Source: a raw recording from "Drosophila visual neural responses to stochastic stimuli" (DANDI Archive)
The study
The authors alter ion channel expression in single cell types of the fly's motion-detection circuit and ask how the timing of excitatory and inhibitory inputs relates to the speed tuning of the direction-selective neurons T4 (light edges) and T5 (dark edges).

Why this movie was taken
It is one of many recordings, by its label a genetic control with the Mi1 driver and no manipulation (T4T5_GC6f_Mi1), for comparison with manipulated flies. The optic lobe of a living female fly was imaged by two-photon microscopy (930 nm). T4 and T5 carry GCaMP6f, brighter as calcium rises. Left: fluorescence, fixed contrast. Right: dF/F against each pixel's 25th percentile in this clip, from -100% (black) to +2034% (white). Visual stimuli were used in the session, but what was shown during this clip, and when, is not stored. The clip covers 0 to 59.69 s, the start of a longer recording; each of 195 frames averages 4 raw frames (about 0.31 s), assuming 13 Hz. Scale not recorded. Stored frames appear already motion-corrected; 547 of 780 raw frames were shifted back by over 8 px, so black margins and jumps are processing effects, and dF/F near the margins is unreliable. Stripes or uniform flicker are probably stray stimulus light. No structures are labelled.

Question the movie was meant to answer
Does T4/T5 fluorescence change during the clip in this control fly, and if so where and when?

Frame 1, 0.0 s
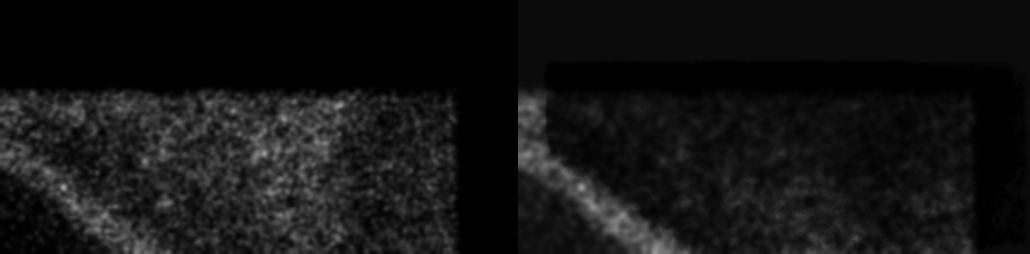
T4 and T5 are the fly's first strongly direction-selective neurons. From other work, T4 dendrites in the medulla compare time-shifted inputs from neighbouring points in space: fast cholinergic excitation from Mi1 and Tm3 along the shaft, with Mi9 at the tips and inhibitory Mi4, C3 and CT1 at the bases (PMC5435463). T5 does the equivalent for dark edges in the lobula, using Tm cells and CT1. Their axons sort by preferred direction into four lobula plate layers (PMC5582866). The study alters channels in single cell types to shift input timing and test whether speed tuning follows; here Mi1 should be intact, so this fly provides the normal reference.

GCaMP6f reports calcium in T4/T5 processes, mostly driven by depolarisation. At the start, they give a dim, grainy signal across a broad expanse of probable neuropil, with slightly brighter patches but no clearly active terminal or layer. That fits low calcium, although photon noise would hide weak responses. An oblique band, separated from the expanse by no clear gap and bordering a dark region, is probably the neuropil edge or the cell layer along it. Its high dF/F means only that these pixels are dimmer at other times in the clip, so I would not read it as calcium entry. Whether a stimulus is on is unknown.

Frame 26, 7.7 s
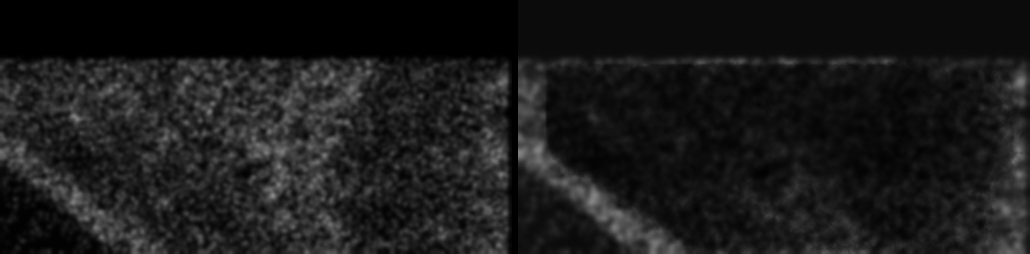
T4 and T5 show no convincing calcium response over most of these 7.7 s. A small patch in the middle of the neuropil brightens from about 0.9 to 1.5 s, with a thin oblique neurite beside it, and is much weaker by 2.5 s. Both stay in place over several frames, so photon noise alone is unlikely; a brief GCaMP6f transient in a few processes, perhaps at the start of recording or stimulation, or a small change of focus could produce them. The broader zone around the patch stays brighter than its neighbour, with a lasting oblique border. That suggests denser labelled processes or higher resting calcium, though I cannot assign it to a lobula plate layer.

The band at the neuropil edge keeps its place and brightness throughout, so its high dF/F does not report an event here; probably these pixels cover dimmer tissue later in the clip, although sustained calcium is not excluded. Intact Mi1 input does not by itself predict activity: T4 usually stays quiet without suitable motion, and the stimulus here is unknown.

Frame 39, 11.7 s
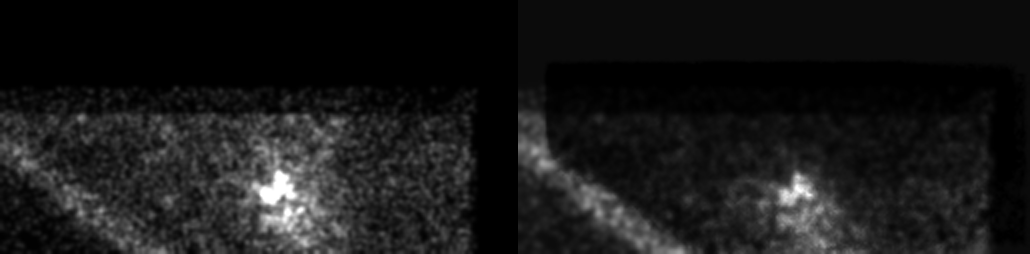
A small group of T4/T5 processes now shows the first convincing calcium rise of the clip, most likely the start of a visual response. Until 10.5 s the neuropil stays near its resting level. At 11.1 s the neurons brighten at one margin of the already brighter central zone, at 11.4 s the signal is stronger and farther in, and by 11.7 s an intense lobed cluster with a dimmer halo fills a site farther still. GCaMP6f is fast enough for such an onset.

The rest of the neuropil barely changes, so this is not uniform stimulus light, although light outside the tissue does begin to rise at about this time, as if the screen were brightening. T4/T5 processes are retinotopic, so a local, advancing signal suggests an edge crossing the receptive fields of successive columns. Three other control flies in this dataset also respond at about 11-13 s, as a stimulus shared across sessions would cause. I cannot yet tell T4 from T5, or dendrites from axon terminals.

The image margins also jump here. The neuropil-edge band stays aligned, which favours calcium, though movement in depth could still alter the cluster's shape.

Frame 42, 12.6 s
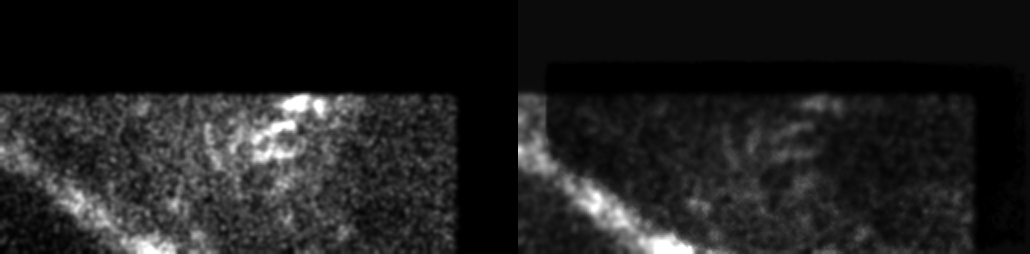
The calcium rise is sweeping across the T4/T5 population from one side of the central zone toward the other, as expected when a moving edge excites successive retinotopic columns. The centre of brightness advances steadily between 11.1 and 12.6 s. The lobed cluster becomes a branched mass at 12.0 s, two roughly parallel bars at 12.3 s, and by 12.6 s a dimmer set of ring-like outlines, with a bright patch ahead of them at the field margin. Different processes lighting and fading in turn would change the outline this quickly without any process changing shape.

Movement in depth was the main alternative, because the margins are displaced. However, the neuropil-edge band keeps its place to within a small fraction of the distance travelled, and in another control fly, whose tissue hardly moves, a cluster of similar lobes and rings crosses its neuropil at the same time. Movement may still sharpen or distort details here.

A thin, curved neurite beside the cluster appears at 12.0 s, extends across the field at 12.3 s and is fragmentary at 12.6 s; it is probably an axon or tangled neurite of responding cells. The dark-centred outlines could be looping terminals or cell bodies. The band begins to brighten from 12.3 s.

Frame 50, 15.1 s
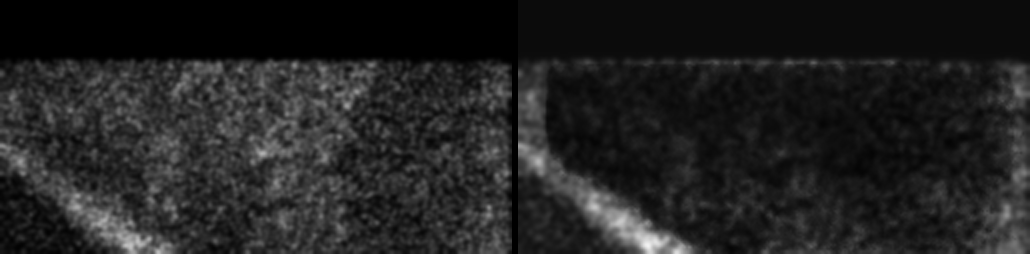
The first sweep of T4/T5 activity runs out at the far margin and calcium returns toward rest. At 12.9 s the ring-like outlines are gone, while a thin, nearly straight neurite with a brighter end stands beside their former site and a patch at the far margin still shines. By 13.5 s nearly all of this has vanished, and through 15.1 s the neuropil gives much the same diffuse, grainy signal as before 11 s, with the central zone's oblique border in view. Each site is bright for well under a second, which suits an edge passing through small receptive fields followed by fast GCaMP6f decay.

The neuropil-edge band behaves differently. It rises from about 12.3 s, reaches more than twice its earlier brightness near 13 s, roughly a second after the main cluster peaks, and loses about half of that rise by 14.5-15 s, all without changing place. That looks more like a real, slower calcium transient than movement. If the band holds T4/T5 cell bodies or their neurites, a larger volume filling and clearing slowly could explain the delay, but its identity is not established. Elevated dF/F at the far margins at 15.1 s is unreliable.

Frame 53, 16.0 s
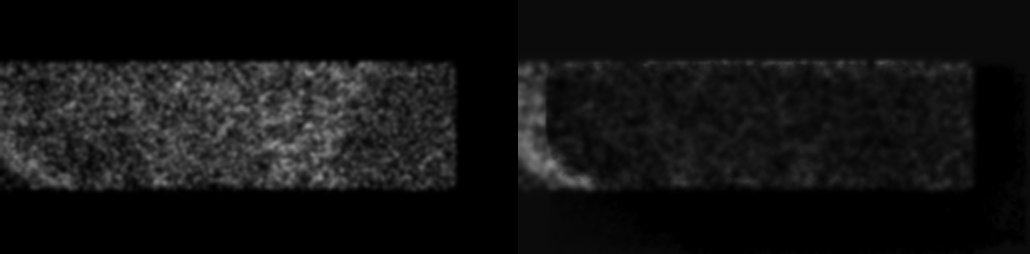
T4 and T5 show no sweeping response now, and the neurons stay at the low, grainy level that followed the first sweep. Light outside the tissue is still higher than before 9 s, so a steady bright screen without a moving edge would explain the silence: T4 responds to light edges that move, not to lasting brightness. A faint short streak in the central zone, clearest from 15.4 s, lies at nearly the same site throughout. It could be a denser group of processes, or a weak calcium rise that dF/F, on so wide a scale, would hardly show.

By 16.0 s part of the image is missing, including the margin where the sweep began at 11.1 s, so silence there cannot be claimed. No bright clusters, neurites or ring-like outlines appear in what remains. The visible part of the neuropil-edge band stays aligned. Its far part is lost from view, so the slow fading seen until 15.7 s cannot be followed in this frame.

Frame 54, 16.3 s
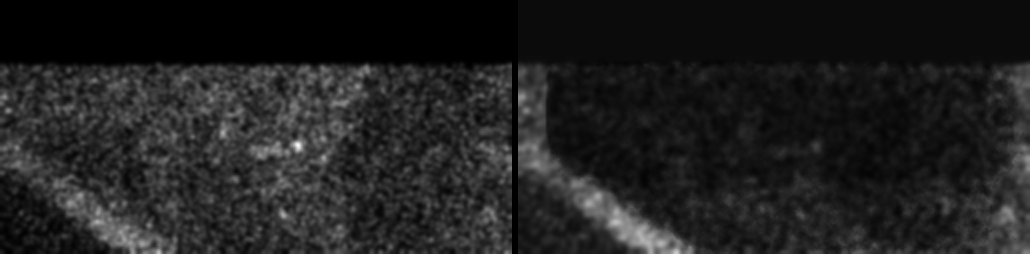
A short T4/T5 process in the central zone now stands out, with one compact bright point at its end, while the surrounding neurons stay at their low, grainy level. It lies at about the site of the faint streak seen at 15.4 s. A bouton or dendritic tip whose calcium has just risen would look like this, but so would a neurite drifting into focus, and photon noise adds to any one frame. Weak dF/F cannot exclude calcium, because the scale reaches +2034% and even a doubling of fluorescence looks dim.

The tissue missing at 16.0 s is in view again. The margin where the sweep began at 11.1 s shows no cluster or ring-like outlines, so no strong response persists there. The neuropil-edge band reappears along its former line, still somewhat brighter than before the sweep and continuing its slow decline, so its return reflects restored view rather than new calcium.

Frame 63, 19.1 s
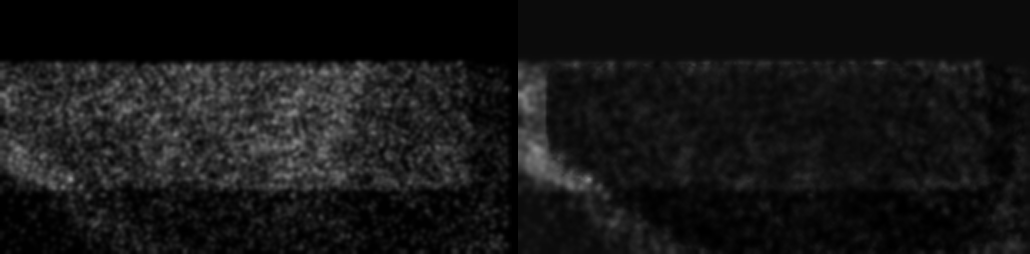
The short T4/T5 process in the central zone loses its prominence over about 1.5 s, and no wider response follows. Its single bright end at 16.3 s is a more diffuse patch at 16.6 s and a short, beaded streak at 17.2 s, all at nearly the same site. By 17.8 s it no longer stands out in single frames, yet this site stays roughly 20% brighter than its surroundings to 19.1 s, which it was not before the sweep. Photon noise alone is therefore unlikely. A small, lasting calcium rise in one or a few processes could do this; so could a thin neurite sitting closer to focus than before. It does not travel as the 11-13 s response did, so I would not count it as a response to a moving edge.

The remaining neurons stay near resting brightness, and the central zone keeps its oblique border, suggesting a broadly similar optical plane. At 19.1 s the deeper part of the field and the lower neuropil-edge band dim together across a straight boundary, probably because shifted raw frames with missing tissue were averaged in, not because calcium fell. Activity there cannot be judged.

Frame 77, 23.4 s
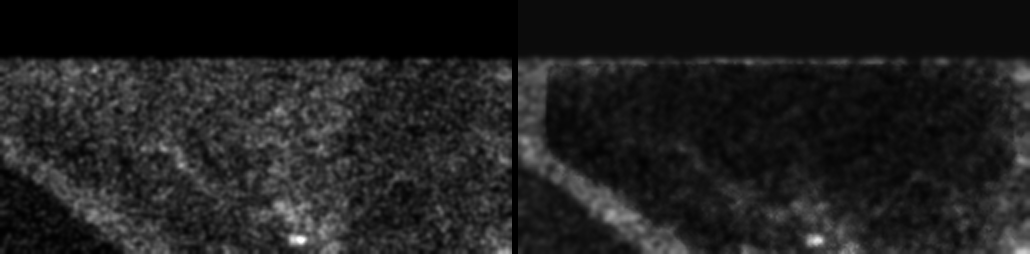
A second calcium rise begins in T4/T5 processes at the same margin of the central zone where the first sweep started at 11.1 s. A compact group shines there by 23.4 s, with a dimmer halo around it. The same tissue was in view and dark at 21.2, 21.8 and 23.1 s, so the onset took no more than about 0.3 s, fast enough for GCaMP6f and a strong depolarisation.

An edge entering the receptive fields of the same few columns is the likely cause. The other controls in this dataset respond at this time too, including one whose tissue barely moves. Light outside the tissue is now falling in this fly and in those others, so this edge is probably dark, which would make T5 rather than T4 the responding cells; that is an inference, since both carry GCaMP and the stimulus is not stored.

A faint oblique neurite appears at the same time, running toward the spot, and could be an axon of responding cells. Elsewhere T4 and T5 stay at their low, grainy level, as local retinotopic activation predicts. The mild dF/F haze at this margin probably reflects a baseline lowered by repeated cropping.

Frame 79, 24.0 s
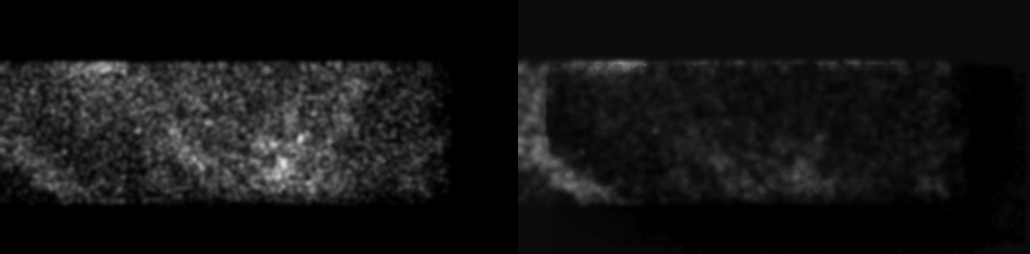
The second response is moving across T4/T5 in the same direction as the first. The compact spot of 23.4 s gives way at 23.7 s to a cup-shaped pair of bright processes farther into the field, and by 24.0 s to several dimmer, separate patches deeper in the central zone. The oblique neurite beside them stays near the same site, so the image as a whole has not slid; the activity has. A moving edge exciting successive retinotopic columns would do this, each set of processes filling with calcium and clearing as the next lights up.

Tilt or movement in depth could also shift which processes are seen. It is less likely, because a control fly with steady tissue shows bright clusters travelling one way across its neuropil at this same moment. The original site is cropped by 24.0 s, so its own decay cannot be timed here. A patch brightening at the opposite margin lies where dF/F is unreliable.

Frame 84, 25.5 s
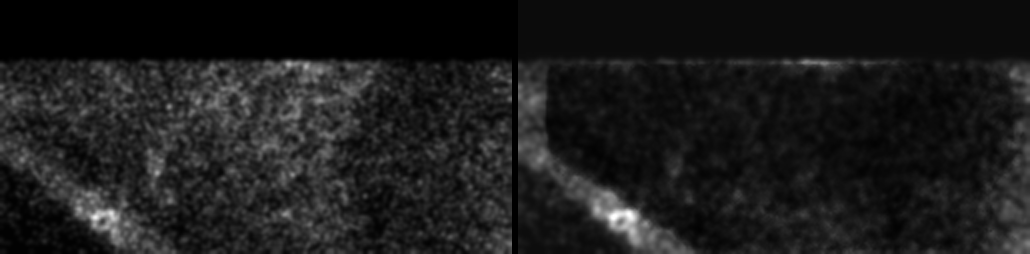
The second sweep reaches its height in the middle of the central zone and then runs on to the far margin. At 24.3 s the active T4/T5 processes form flat, intense bars with branches. By 24.6 s a knob with a smaller bright bead beside it lies farther along, and a beaded neurite stands alongside. Knob and bead dim at nearly the same site by 24.9 s and are almost gone by 25.2 s, as calcium clearance reported by GCaMP6f would predict. The path and its pace, about 2 s across the visible zone, resemble the first sweep, while the processes lit differ in detail; a different set of cells, such as T5 after T4, could account for that.

At 25.5 s a small bright ring lies in the neuropil-edge band, on a stretch that was in view without it at 24.9 s, though dimmed by missing data. It could be a cell body with a GCaMP-poor nucleus, or a looped process. It follows the cluster by about a second, the same delay the whole band showed after the first sweep, so a slower calcium rise in or near cell bodies is plausible; one ring cannot prove it. Elsewhere T4 and T5 stay near resting brightness.

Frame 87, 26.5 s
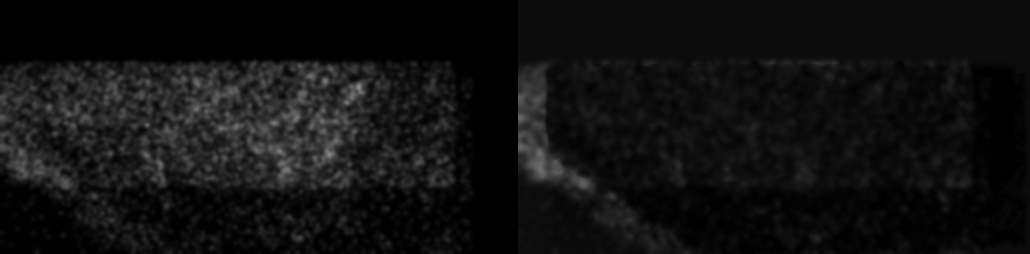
T4 and T5 return to their low, grainy level after the second sweep, and no new calcium response appears in the tissue that stays in view. The ring in the neuropil-edge band is short-lived: by 25.8 s its outline has given way to a dimmer, compact patch near its former upper rim, and by 26.2 s this has blended into a broad, uneven brightening of the band that is still above its later resting level. A cell body losing calcium would dim in place like this, and the band faded slowly after the first sweep too. The change of outline within about 0.3 s could instead mean a looped process leaving focus, or noise sharpening the ring in one frame, so its identity as a cell body stays uncertain.

A faint remnant of the beaded neurite lingers near its earlier site, so the labelled anatomy there has not left view. At 26.5 s the lower tissue and band dim together across a straight boundary, as at 19.1 s, so missing tissue in averaged frames, not calcium clearance, probably explains it.

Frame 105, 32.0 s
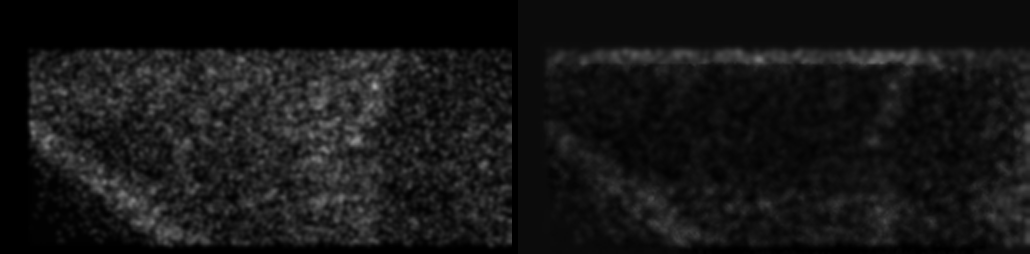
T4 and T5 show no convincing calcium response here; the main event is a shift of the tissue between 30.2 and 31.1 s. Until then the neurons stay at their low, grainy level and the central zone keeps its oblique border. By 32.0 s the neuropil-edge band and that border have both moved the same way by a similar amount, as sideways tissue movement or its imperfect correction would do.

The band's dF/F falls sharply by 31.1 s, yet its fluorescence at 32.0 s remains clear, so calcium clearance is unnecessary. The band now covers pixels that usually hold brighter neuropil, while its former pixels lie partly over the dark exterior. This supports my 7.7 s idea of a low local baseline, and shows that the band does not always stay aligned.

The faint oblique dF/F streak in the central zone from 31.1 s is probably its displaced border too. A weak rise in processes there cannot be excluded.

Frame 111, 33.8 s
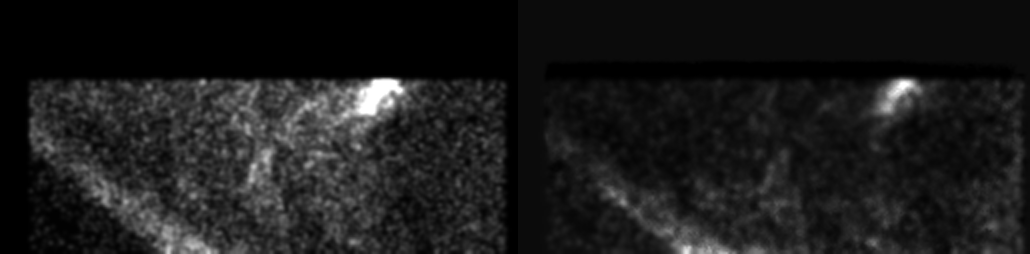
A third wave of T4/T5 activity begins, this time at the opposite margin of the central zone from the first two. A faint streak along the zone's oblique border at 32.9 s becomes two linked lobes at 33.2 s and a solid, elongated mass at 33.5 s, while most of the neuropil barely changes. By 33.8 s its centre has moved inward. It therefore enters where the earlier sweeps left and heads the other way, as an edge moving in the reverse direction would drive it across the retinotopic map.

The active processes also lie nearer the zone's border than those of the first two sweeps, even allowing for the sideways shift at 30.8 s. From other work, T4 and T5 axons preferring opposite directions end in different lobula plate layers, 1 and 2 for horizontal and 3 and 4 for vertical motion (PMC5582866). A second strip lit by reversed motion fits that layout, so these are probably lobula plate terminals, though nothing is labelled. Light outside the tissue rises again, which favours a light edge and T4.

Thin branching neurites appear by 33.8 s and the neuropil-edge band brightens, as it did during the first sweep. Other controls in this dataset respond at this time as well.

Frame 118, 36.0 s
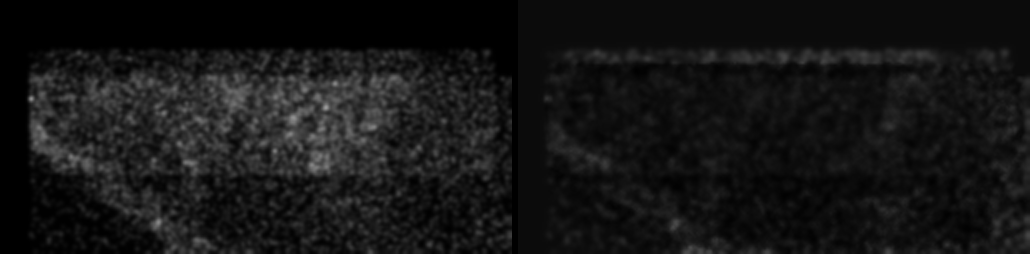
The third response sweeps through T4/T5 in the direction opposite to the first two and at about the same pace. The hooked mass resolves at 34.2 s into rounded lobes, then at 34.5 s into a beaded chain leading to a dark-centred ring. By 34.8-35.1 s only a compact pair of spots with an attached thin neurite remains, near the margin where the earlier sweeps began, and by 35.4 s little is left. Terminals filling with calcium column after column, each clearing in a few tenths of a second, would carry brightness along in this way. The lobes and rings keep to one strip along the zone, as terminals of a single layer would.

The separate neurite beside the cluster also lights progressively in the same direction from 33.8 to 34.5 s, while the neuropil-edge band moves much less, so this is not a sideways slip of the tissue. Movement in depth may alter details, but a control fly with steady tissue shows the same one-way travel at this time.

T4 and T5 then return to their low, grainy level. The dim lower tissue at 36.0 s, beyond a straight boundary, is again probably missing raw-frame data.

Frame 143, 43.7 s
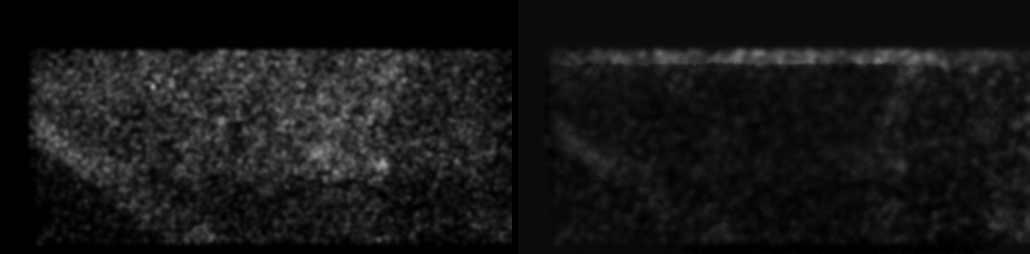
T4 and T5 show no sweeping response over these 7.7 s, and most of the neuropil keeps its low, grainy level. In other flies of this dataset stray light stays high through this interval, as between the first two sweeps, so a bright but motionless screen is the likely reason. Short bright processes beside the central zone change outline at 36.9-37.5 s; traces are still recognisable at 38.2 s and they merge into the neuropil by 39.1 s. They could be a small calcium rise in a few cells, or neurites crossing focus. The faint dF/F streak along the central zone's oblique border recurs throughout, as a lasting displacement would produce; calcium in a few responding columns would rise and decay.

The neuropil-edge band is clear from 38.5 to 41.2 s, while cropping and missing data explain its partial loss at 42.5 and 43.7 s.

At 43.7 s a compact bright spot appears on the central zone's oblique border, midway along the strip used by the third sweep and not at either margin where sweeps began. It was not evident at 42.5 s, although the crop edge lay nearby. One frame cannot separate a local calcium rise from focus or noise, nor establish a fourth event.

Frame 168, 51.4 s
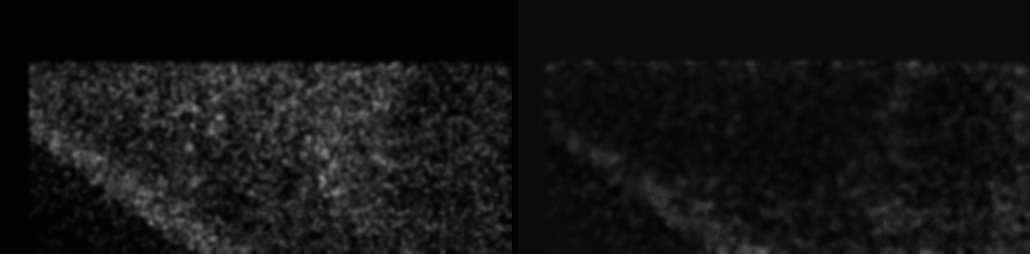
A fourth wave of activity crosses T4/T5, in the same direction as the third. A compact spot lights at 45.8 s toward the margin where the third sweep entered and is a pair at 46.2 s. At 46.5 s an intense, beaded cluster lies along the zone's oblique border, at 46.8 s two bright lobes stand farther on, and at 47.1 s a single patch is left at the edge of the cropped view. By 47.4 s only weak patches near the far margin remain, with a thin, straight neurite beside the zone. Successive columns driven by a moving edge would produce this one-way advance, and the active strip lies near the border, as in the third sweep, which fits terminals of the same layer.

The other control flies respond at this time too. Stray light is falling in two flies of the dataset where it is clear, so the edge is probably dark and the cells T5, where the third sweep was probably T4. That pairing, light then dark in one direction, also fits the first two sweeps.

By 48.9 s patches and neurite have faded, though missing data dim the margin in that frame. At 50.2 and 51.4 s, with that tissue back in view, T4 and T5 show only their low, grainy level. The 43.7 s spot was already absent at 44.9 s and remains unexplained.

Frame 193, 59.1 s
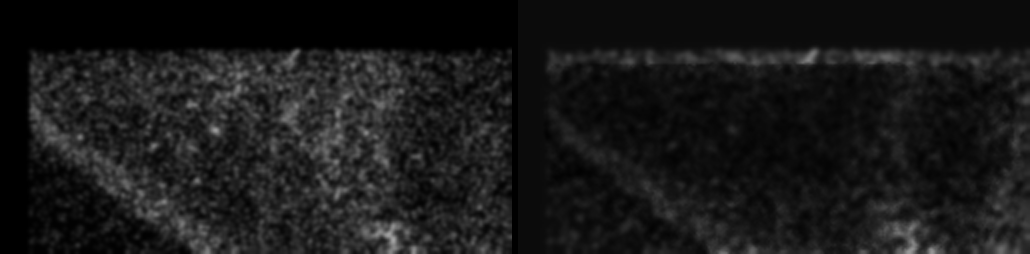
A fifth T4/T5 response is starting, at the margin of the central zone where the first and second sweeps began and the third and fourth ended. A branched, lobed patch shines there at 59.1 s; the same tissue was in view and dim at 58.5 s, and missing data dim it at 58.8 s, so it lit within about 0.6 s. The start comes 48 s after the first sweep's. With two sweeps one way and two the other in between, a repeating stimulus cycle that has returned to its first direction is the likely reason. The other flies in this dataset are also becoming active now, with stray light rising again as it did before the first sweep.

Before this, T4 and T5 stay at their low, grainy level. Several small bright points beside the central zone hold their places from 49 to 57 s, so they are probably fixed, brightly labelled varicosities or cross-cut neurites; other single points, as at 53.8 and 55.4 s, do not persist and could be noise. A short oblique process at the opposite margin holds its place at 57.8 and 59.1 s, but that strip has only just come into view, so its high dF/F is not evidence of activation.

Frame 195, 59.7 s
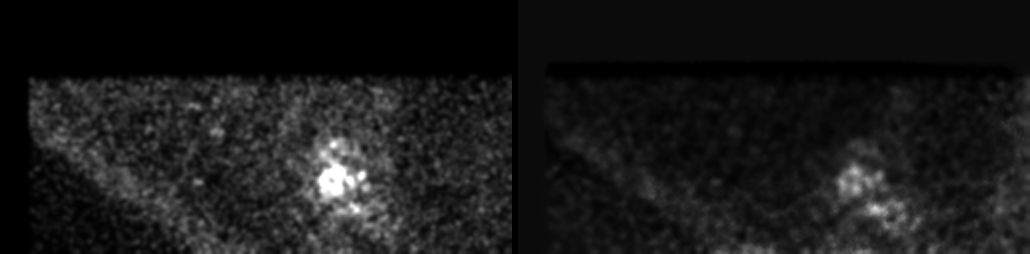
The fifth wave of T4/T5 activity advances into the central zone in the same direction as the first two sweeps and at a similar pace. The branched patch at the zone's margin becomes an oblique, lobed mass at 59.4 s. By 59.7 s an intense rosette with a small dark centre and separate beads lies deeper in the zone, leaving a dimmer patch behind. The rosette lies well inside the oblique border, as the first sweep did and unlike the third and fourth, so activity has returned to the first strip along with the first direction. That is what direction-selective terminals sorted by layer should do when an edge moves that way again. If the light rises as before, this is a light edge and T4, but the polarity is inferred.

A small bright point elsewhere in the neuropil stays in place, so a sideways slip of the whole image is not the cause, and a control fly with steady tissue shows the same kind of advance at this moment. The rosette could be a cluster of boutons filling together or a cell body with a GCaMP-poor nucleus; within a travelling wave, boutons seem likelier.

The rest of T4/T5 stays low, and the clip ends before any decay.

